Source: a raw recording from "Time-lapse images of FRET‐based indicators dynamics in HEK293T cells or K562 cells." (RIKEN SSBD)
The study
Clustered protocadherins are cell-surface adhesion proteins involved in neuronal self-recognition. The authors test fluorescent FRET indicators of protocadherin binding between cells. Two separately transfected live human HEK293T populations were mixed and imaged 24 h later: here one carries the mouse γB2γA3 chimera (γB2 with EC2-EC3 from γA3) with donor mTurquoise2 in EC1, the other γB2 with acceptor Venus in EC5. Both lack the intracellular domain and have optimized linkers.

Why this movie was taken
It is one of many one-minute close-ups of single donor-acceptor contacts, made to compare original with optimized linkers and matched with mismatched pairs; this pair differs in EC2-EC3. Top, cyan: donor (405 nm excitation). Bottom, yellow: acceptor excited directly at 515 nm, not a FRET channel. Both panels show the same 27.6 x 7.2 µm field (60x, one confocal plane), 0.046 µm per pixel, lightly smoothed, enlarged 3x, fixed contrast per channel, no drift or fading correction. 60 frames, about 1.03 s apart, 0 to 61.0 s. Between frames 10 (9.3 s) and 11 (10.4 s) a full-power 515 nm pulse was aimed at an undrawn 2.8 µm circle, about 52% from left and 40% from top of each panel. In this assay, donor brightening there would indicate FRET.

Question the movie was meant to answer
Do donor and acceptor signals at the contact change after the pulse, and if so where and how?

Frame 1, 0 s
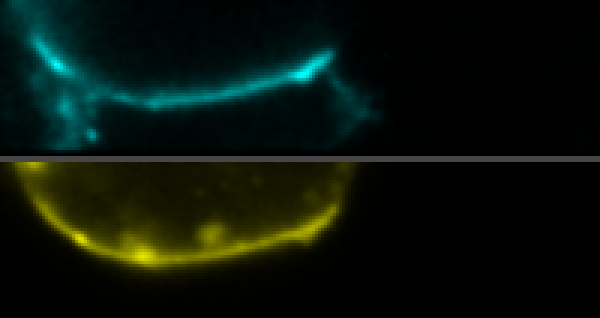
Two HEK293T cells meet along a curved contact. The Venus-γB2 acceptor cell lies above it, with haze and blurred bodies inside that are probably protein in the secretory or endocytic pathway. The donor cell, carrying the mTurquoise2 chimera, lies below, and its thinner free membrane peels away at the right-hand corner. More donor membrane crowds the left end, perhaps from folds or a second cell.

From other work, clustered protocadherins bind in trans as antiparallel EC1-EC4 dimers, with EC1 facing EC4 and EC2 facing EC3. That should bring EC1 donor near EC5 acceptor. Here EC1 and EC4 match but EC2-EC3 do not, so binding is expected to be weak. Without intracellular domains, the proteins lack their usual cytoplasmic partners.

Before the pulse, both proteins follow the same arc and are brighter there than on nearby free membrane, especially the donor near the right corner. Some recruitment or trapping at the contact is plausible, but membrane folding or tilt could contribute. Shared position at confocal resolution does not prove nanometre-scale binding.

The pulse will target this right end of the contact. Destroying Venus there should brighten local mTurquoise2 if FRET had been quenching it; without FRET, donor should stay flat.

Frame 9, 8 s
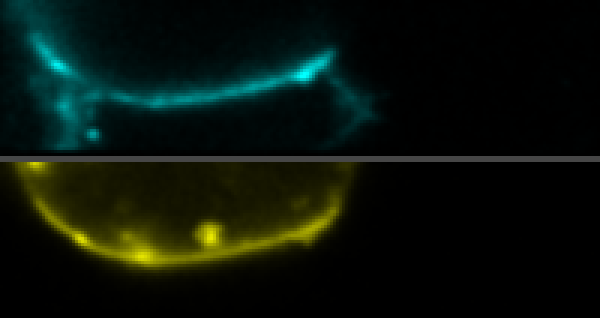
The contact holds steady over these eight seconds before the pulse. mTurquoise2-chimera and Venus-γB2 keep the same arc, and the donor-rich stretch near the right corner neither spreads nor shifts. The membranes are not visibly sliding or separating, although individual proteins could still diffuse or exchange within this unchanged pattern. Venus on the membrane may fade slightly, probably from repeated imaging, so later losses must be judged against that.

The clear change is inside the acceptor cell. A roughly 1 µm Venus-bearing body just behind the contact brightens and sharpens progressively, mostly by 5-7 s, while hardly moving sideways. It is probably an endosome or secretory carrier, or a cluster of them, drifting into the focal plane. A rise in luminal pH could also brighten Venus, but the sharpening favours focus. No matching donor spot appears there, so nothing suggests it carries protein pulled from the neighbour. Smaller Venus spots come and go around it, consistent with ordinary vesicle traffic.

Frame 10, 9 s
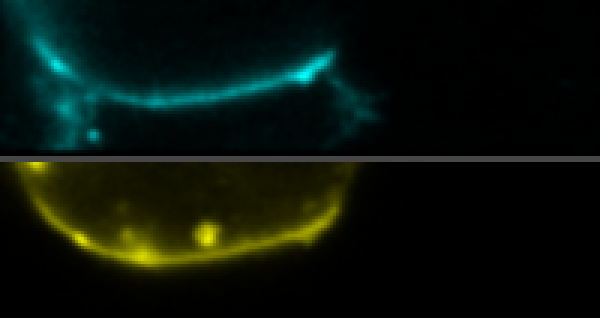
The contact is still at rest, and this is its last look before the pulse. The mTurquoise2 chimera and Venus-γB2 hold the same arc as a second ago, including the donor-rich stretch near the corner that the pulse will hit. Donor there has varied by only about 1% from frame to frame, so any larger step in the next frame can be compared with a stable local baseline.

The livelier parts lie away from the adhesive interface. Just past the corner, the donor cell's thin free membrane looks more frayed than a second ago, probably small actin-driven ruffles or protrusions moving through the plane, though it is dim enough for noise to contribute. Inside the acceptor cell, the large Venus-bearing body stays put, while a small spot near the corner shifts about 0.3 µm, mostly along the contact, and starts to merge with the membrane's glow. That could be a vesicle jostling beneath the surface; one step cannot show outward transport or delivery to the contact.

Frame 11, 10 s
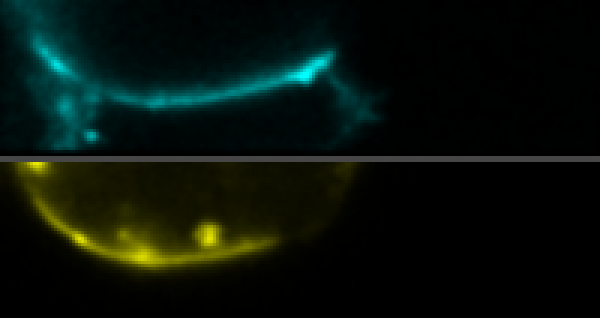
The pulse has destroyed nearly nine tenths of the Venus signal on the acceptor cell at the corner end of the contact, without visibly pulling the cells apart. Venus-γB2 now fades out abruptly where the bleached stretch begins. The cell's dim edge remains in place there, and the large Venus-bearing body and membrane farther along persist, so this is local bleaching rather than retraction or rapid internalization.

Opposite the loss, the mTurquoise2 chimera brightens by about 7-8%, well above its roughly 1% frame-to-frame variation, while the unbleached arc gains no more than about 2%. That is the direction release from FRET would take, suggesting that a few mismatched proteins may hold donor and acceptor within nanometres, by weak trans binding or crowding. The step is small enough for other causes. The corner shifts slightly at the same time, and in other work intense yellow-exciting light alone raised some cyan proteins by 10-15% (PMC3072413). A cyan-emitting Venus product is less likely: the pulse also dims Venus on the acceptor cell's free margin, and no comparable donor-channel signal appears there. The faint vesicle near the corner is gone from view, probably bleached too.

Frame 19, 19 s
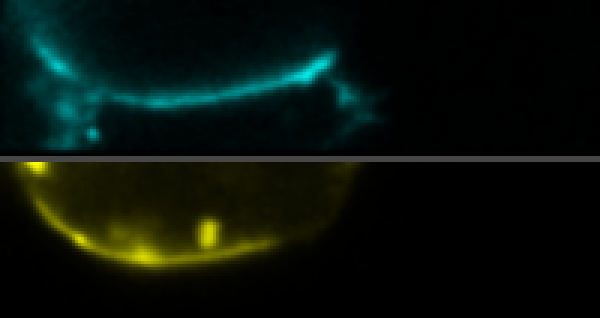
Venus-γB2 barely refills the bleached corner end of the contact in nine seconds. The boundary with unbleached membrane stays within about 0.1 µm of its starting point. A freely diffusing membrane protein would probably have blurred it by about a micrometre, so most of this Venus-γB2 seems slow or held, perhaps by weak trans binding, cis clustering or crowding. Bleaching above and below the plane also shrinks the nearby supply.

Opposite it, the mTurquoise2 chimera loses much of its gain. The corner stands about 5% above its earlier level until 17 s, then only 2-4% by 18-19 s, while the unbleached arc stays level, so general imaging fade of the arc does not explain it. Venus is still missing, so FRET cannot have resumed. Settling of the corner, which flattens and slides about 0.1 µm toward the donor cell, could lower the signal, as could relaxation of donor transiently activated by the pulse. Either way, the lasting plateau expected of simple dequenching is not seen.

Beyond the corner, the donor cell's free membrane gathers a small bright patch from about 17 s, probably a ruffle or fold, with no Venus counterpart.

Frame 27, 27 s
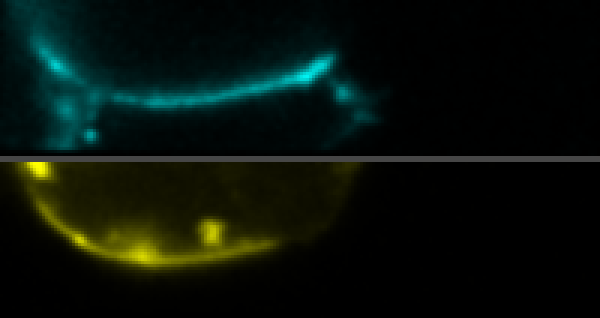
Venus-γB2 remains largely held in place: 17 s after the pulse, the bleached corner end of the contact is still dark and its edge has moved by no more than about 0.1 µm. This strengthens the case for slow or trapped protein, though a depleted supply above and below the plane still contributes. Venus on the acceptor cell's dim free margin past the corner does not refill either, so slow return is not peculiar to the adhesive stretch. Venus also dims slightly on membrane far from the pulse, so repeated imaging is eroding what could refill the gap.

Opposite, the mTurquoise2 chimera keeps only a small part of its gain, about 2-3% above its level before the pulse, so the softening at 19 s was lasting. The corner keeps flattening and sliding toward the donor cell, so a residue this small cannot be assigned to dequenching.

Inside the acceptor cell, the large Venus-bearing body becomes slightly less elongated and dims by under a tenth, probably turning or shifting in focus, with bleaching contributing. At the cell's far margin, beyond the opposite end of the contact, another Venus-bearing body has brightened steadily since before the pulse while nearby membrane fades, so it is probably moving into focus or gathering protein. No piece of either visibly reaches the contact.

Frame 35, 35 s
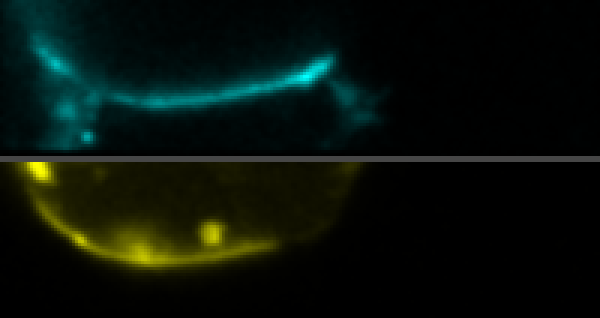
Venus-γB2 still does not refill the bleached end of the contact 25 s after the pulse. The edge of the dark stretch lies where the pulse left it, to within about 0.1 µm. This again favours slow or held protein over free diffusion, though the depleted supply still matters. The mTurquoise2 chimera at the corner now averages only 1-2% above its level before the pulse, about the size of its ordinary variation, and no brighter relative to the unbleached arc. Its brief gain has essentially gone although the acceptor is still missing, which returning FRET cannot explain.

Behind an unbleached stretch near the other end, a faint Venus spot appears at 30 s and moves about 0.8 µm deeper into the acceptor cell by 33 s, then stalls, dimming at 34 s and showing again at 35 s. It is probably a vesicle; at roughly 0.3 µm/s, motor transport is possible, but its origin at the contact was not seen. The large Venus-bearing body only rounds up further.

Beyond the corner, the donor patch that gathered from about 17 s spreads into diffuse membrane, fitting a ruffle rather than a stable adhesive cluster.

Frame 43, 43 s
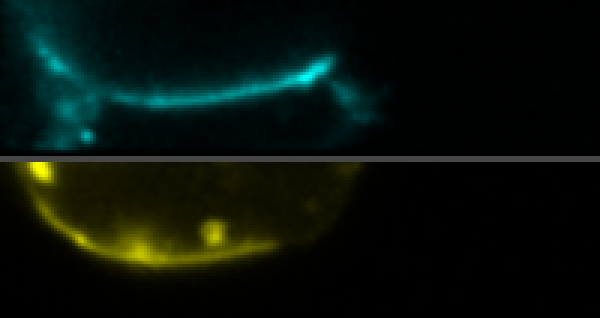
The acceptor cell brings still-fluorescent Venus-γB2 into the bleached zone by vesicle traffic, but the contact there stays dark. A faint spot emerges behind the bleached membrane around 38-39 s and creeps about half a micrometre toward the cell's side margin by 43 s. It is probably an endosome or secretory carrier that arrived from unbleached cytoplasm or from another focal plane. Its slow, short path does not distinguish motor transport from jostling, and no fusion with the membrane is visible. The vesicle followed earlier near the other end fades out by 38 s, most likely leaving focus.

At the contact, Venus-γB2's bleached edge holds its position 33 s after the pulse. The mTurquoise2 chimera at the corner hovers about 2% above its earlier level, no more than the drift of the unbleached arc, so neither lasting dequenching nor a stable cyan product of Venus is evident. Donor membrane at the far end of the contact keeps dimming gradually, through fading or a slow change of focus, while the free membrane past the corner begins to gather a bright patch again from about 40 s.

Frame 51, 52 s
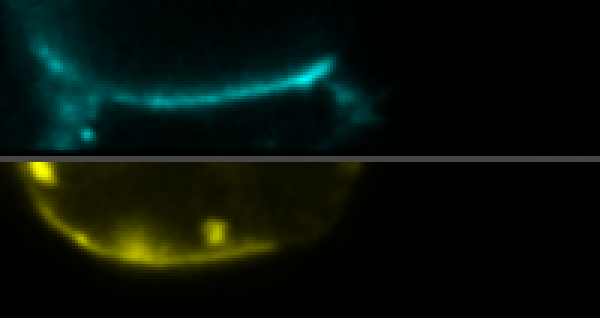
The bleached stretch of the contact still gains no acceptor. Forty-two seconds after bleaching, Venus-γB2 ends abruptly at nearly the same point along the membrane, so neither lateral exchange nor vesicle traffic is measurably resupplying it. Opposite the gap, the mTurquoise2 chimera is back at about its level before the pulse. The corner is still the brightest part of the donor arc, but it already was, so its brightness no longer records a response to the pulse.

The Venus vesicle behind the bleached membrane drifts about 0.5 µm toward that membrane between 44 and 49 s while fading out, and is last seen well under a micrometre from it. It may have left the focal plane, with imaging fade contributing. No Venus gain appears on the nearby membrane, so nothing shows that it fused, although so faint a cargo could be diluted beyond detection.

The large Venus-bearing body stays in place behind unbleached contact. Past the corner, the donor cell's free membrane again carries a bright patch, so ruffling or folding recurs there. Deep inside the donor cell, a very faint mTurquoise2 spot appears at 51-52 s, perhaps a vesicle entering focus, well away from the contact.

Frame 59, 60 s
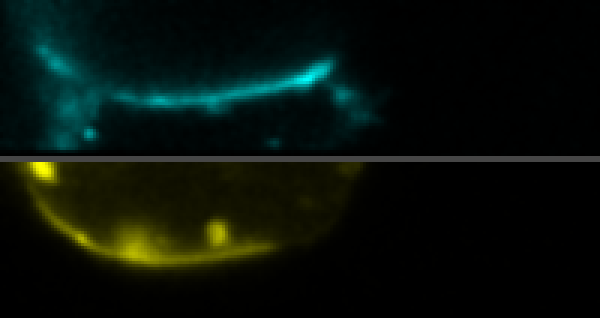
The donor cell forms a small mTurquoise2-bearing bulge on the cytoplasmic side of the contact, faint at 53-55 s and distinct from 56 s onward. It reaches roughly half a micrometre inward and stays attached through 60 s. It could be a membrane fold, an endocytic invagination, or a carrier arriving beneath the membrane. Because no spot is seen approaching or leaving, its direction of traffic is open. It lies directly across the contact from the acceptor cell's large Venus-bearing body, perhaps by chance, but carries no matching Venus, so it shows no uptake of partner protein. It is nearly 3 µm from the bleached edge, which argues against a response to the pulse.

The faint mTurquoise2 spot deeper in the donor cell sharpens by 60 s, supporting a vesicle entering focus. A dim Venus spot also appears behind the bleached membrane, perhaps the earlier vesicle returning to focus or another one.

Fifty seconds after bleaching, Venus-γB2 has not refilled the contact, yet donor at the corner sits at or slightly below its level before the pulse. Acceptor loss is local and lasting; the donor response was local but brief.

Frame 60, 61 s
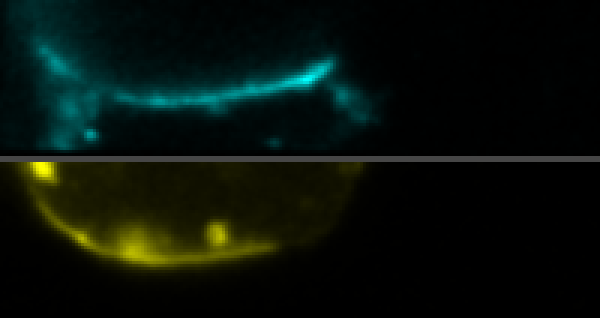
The contact does not visibly change in this last second. On the acceptor cell, Venus-γB2 still stops at the same point, 51 s after the pulse, and the mTurquoise2 chimera opposite the gap shows no gain over its starting level. The donor cell's small inward bulge stays attached, so it has neither pinched off nor flattened. The dim Venus spot behind the bleached membrane weakens, but by no more than its usual flicker, so it is no evidence of fusion.

The movie therefore ends with a local, lasting loss of acceptor and no remaining donor gain. The 7-8% donor step at the pulse was real and confined to the bleached stretch, but most of it was gone within about ten seconds. In two matched γB2 contacts from the same set, donor rose by about 25% and 40% and stayed up while Venus remained bleached. Against that, this mismatched pair shows at most a trace of FRET, and transient donor photoactivation or movement of the corner could supply much of the step. Poor refilling points to slow or held Venus-γB2, with a depleted supply contributing, but matched contacts refill no better, so it does not measure trans binding.

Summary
Two HEK293T cells meet through mTurquoise2-γB2γA3 on one and Venus-γB2 on the other. In other work, protocadherins bind across such contacts through antiparallel EC1-EC4 domains (PMC5106212); this pair is mismatched at EC2-EC3, so weak binding is expected. Until 9 s both proteins share a steady arc, while a roughly 1 µm Venus-bearing body sharpens inside the acceptor cell. The pulse, seen in the 10 s frame, destroys nearly nine tenths of Venus at the corner end of the contact without separating the cells. Donor opposite steps up by 7-8%, falls to 2-4% by 18-19 s and is back at its starting level by about 50 s. Through 61 s, Venus does not visibly refill the gap and its edge moves by no more than about 0.1 µm, so much of the protein is probably slow or held. Most of the unbleached donor arc keeps its brightness, but donor membrane at the far end dims by over a quarter. Elsewhere, membrane traffic continues: a donor patch past the corner gathers from about 17 s, spreads out by 35 s and gathers again after 40 s, faint Venus vesicles come and go, and the donor cell forms an inward bulge from about 55 s.

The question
Both signals change at the pulse, but only the acceptor change lasts. Venus-γB2 falls to about 12% between 9 and 10 s along the corner end of the contact and stays below a fifth to 61 s. The mTurquoise2 chimera rises 7-8% on the same stretch in the same frame, against about 1% ordinary variation and a rise of no more than about 2% on the unbleached arc, then loses most of that within ten seconds although Venus is still absent. In two matched γB2 contacts from the same set, the same assay raises donor by about 25% and 40%, lasting to the end; three other contacts of this mismatched pair rise only about 2-4%, without a lasting gain. So the mismatched pair gives at most a trace of FRET. A cyan-emitting Venus product is unlikely to explain the step, because bleached free margin of the acceptor cell shows no matching signal. Photoactivation of the cyan donor by the pulse, reported for CFP and Cerulean (PMC3072413), or flattening and shift of the corner could contribute, as could crowding rather than specific binding.

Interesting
1. Venus-γB2 keeps a sharp bleach edge for 51 s despite lacking its intracellular domain. Trans binding is not needed to explain it: matched contacts refill no better, and the dim free margin of this cell does not refill either. Cis contacts, crowding or depletion above and below the plane remain possible. Confidence is high for poor refilling, low for its cause. Bleach smaller spots on free membrane and test cis- and trans-binding mutants.

2. The donor cell forms a half-micrometre inward bulge at an unbleached stretch, directly across from the acceptor cell's large Venus-bearing body, faint at 53-55 s and still attached at 61 s. It could be a fold, an endocytic invagination or an arriving carrier. Confidence is high that it is real, low for its identity. Image z-stacks with clathrin or dynamin markers, with and without endocytosis inhibitors.

3. Venus-bearing bodies persist inside the acceptor cell, and one at its far margin brightens by over half during the first 40 s while nearby membrane fades. They may be endosomes or secretory carriers holding γB2, but movement into focus could explain the brightening. Confidence is moderate that they are internal stores. Test with Rab5, Rab7 and Golgi markers, and surface-only labelling.

